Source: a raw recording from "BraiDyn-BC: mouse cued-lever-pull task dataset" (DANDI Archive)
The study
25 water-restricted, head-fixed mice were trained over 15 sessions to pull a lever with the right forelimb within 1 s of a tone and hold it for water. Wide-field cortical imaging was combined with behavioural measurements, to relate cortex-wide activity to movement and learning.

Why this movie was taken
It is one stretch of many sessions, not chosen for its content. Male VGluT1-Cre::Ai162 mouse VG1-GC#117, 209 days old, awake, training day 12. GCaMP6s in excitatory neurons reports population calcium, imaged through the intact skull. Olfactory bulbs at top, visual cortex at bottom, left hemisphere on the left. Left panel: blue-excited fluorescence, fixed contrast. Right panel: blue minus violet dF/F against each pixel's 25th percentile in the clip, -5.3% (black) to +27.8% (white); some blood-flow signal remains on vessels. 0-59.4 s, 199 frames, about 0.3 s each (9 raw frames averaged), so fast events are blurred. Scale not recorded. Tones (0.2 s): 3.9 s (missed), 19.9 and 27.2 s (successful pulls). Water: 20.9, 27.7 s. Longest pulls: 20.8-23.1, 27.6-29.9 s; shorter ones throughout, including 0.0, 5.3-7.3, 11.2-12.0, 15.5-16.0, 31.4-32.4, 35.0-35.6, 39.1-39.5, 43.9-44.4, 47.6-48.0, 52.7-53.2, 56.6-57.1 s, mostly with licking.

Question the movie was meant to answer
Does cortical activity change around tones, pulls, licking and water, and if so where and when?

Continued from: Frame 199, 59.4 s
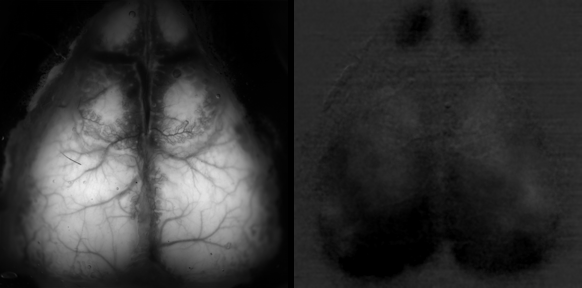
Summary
Excitatory neurons across the dorsal cortex repeatedly moved through a cycle of activation, shutdown and trough, latterly every 4-5 s and usually with a pull. In other mice, self-initiated lever pulls also favour particular phases of slow cortical oscillations (PMC9671502). Around pulls, probable motor and lateral, mouth-related areas often activated first in both hemispheres (31.5, 34.8, 47.4 s), fitting licking and limb drive. Medial, probably limb and trunk, somatosensory cortex then strengthened, with the left stronger only in the later bouts (45.0, 48.3, 57.3 s).

Most pull bouts spread across nearly the whole cortex (6.6, 24.3, 28.2, 36.0, 40.5, 45.0 s). Shutdown usually began frontally and took about 0.6-0.9 s, plausible for GCaMP6s after firing drops. The trough then usually passed backward (25.8-27.3, 37.2-38.4, 57.9-59.4 s) while frontal cortex recovered, but once ran forward (51.0-52.5 s). The olfactory bulbs mostly followed the cortex, typically 0.3-0.6 s later and sometimes by more than a second (33.0 s), perhaps through breathing or sniffing. Baseline is a low percentile, so some dips are simply quiet. Blood volume dipped 0.6-1 s after activity and had largely recovered during several posterior troughs, so reduced firing is their likelier cause.

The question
Partly. Activity clearly changes around pulls: bilateral frontal and lateral activation near onset (31.5, 34.8, 47.4 s), then medial somatosensory activity during or just after them (32.1-33.3, 45.0, 48.3, 57.3 s). Frontal patches sometimes precede movement (15.0, 38.4 s).

Tone effects are suggestive but unresolved. Paired frontal patches of about 4% appeared within 0.3-0.6 s of the missed tone (4.2 s) and of the first successful one (20.1-20.4 s), before any pull or lick, but at the third tone they had begun earlier (27.0 s). Similar patches arose without sound (9.6, 15.0, 38.4 s); roughly a quarter of comparable quiet moments showed a rise as large. Water has no separable signature: near-global activation came 0.5 s after one reward (28.2 s) and 3.4 s after the other (24.3 s), where a second pull, licking and the clip's strongest body movement preceded it, and it also occurred unrewarded (36.0 s). Licking accompanied nearly every pull, so its contribution cannot be isolated. Three tones and 0.3 s averaging limit the answer.

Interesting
1. Posterior, probably visual, cortex falls below baseline while frontal cortex activates or recovers (34.8, 47.4, 55.8, 59.4 s), the fall beginning before the pull. This could be a travelling low-excitability phase or active suppression. The pattern is fairly certain and reduced firing is likely, since blood absorption was near baseline. Electrophysiology with separate haemodynamic imaging, aligned to spontaneous movement and pupil size, would test it.

2. A small left medial somatosensory focus recurs around later pulls (45.0, 48.3, 57.3 s), but most early bouts favoured the right, and another session of this mouse showed no left bias. It may combine right-forelimb feedback with changing posture. Low confidence in a forelimb signature; map limb areas by touch, track the body, and compare active with passive lever movement.

3. Frontal and lateral cortex sometimes jump to near 20% or more within one frame at a pull (31.5, 47.4 s), whereas most pulls build over several frames. Vigorous licking onset could do this, or hypersynchrony of the kind reported in some GCaMP6 lines (PMC5604087). The jumps are certain, the cause open. Record field potentials and film the face.

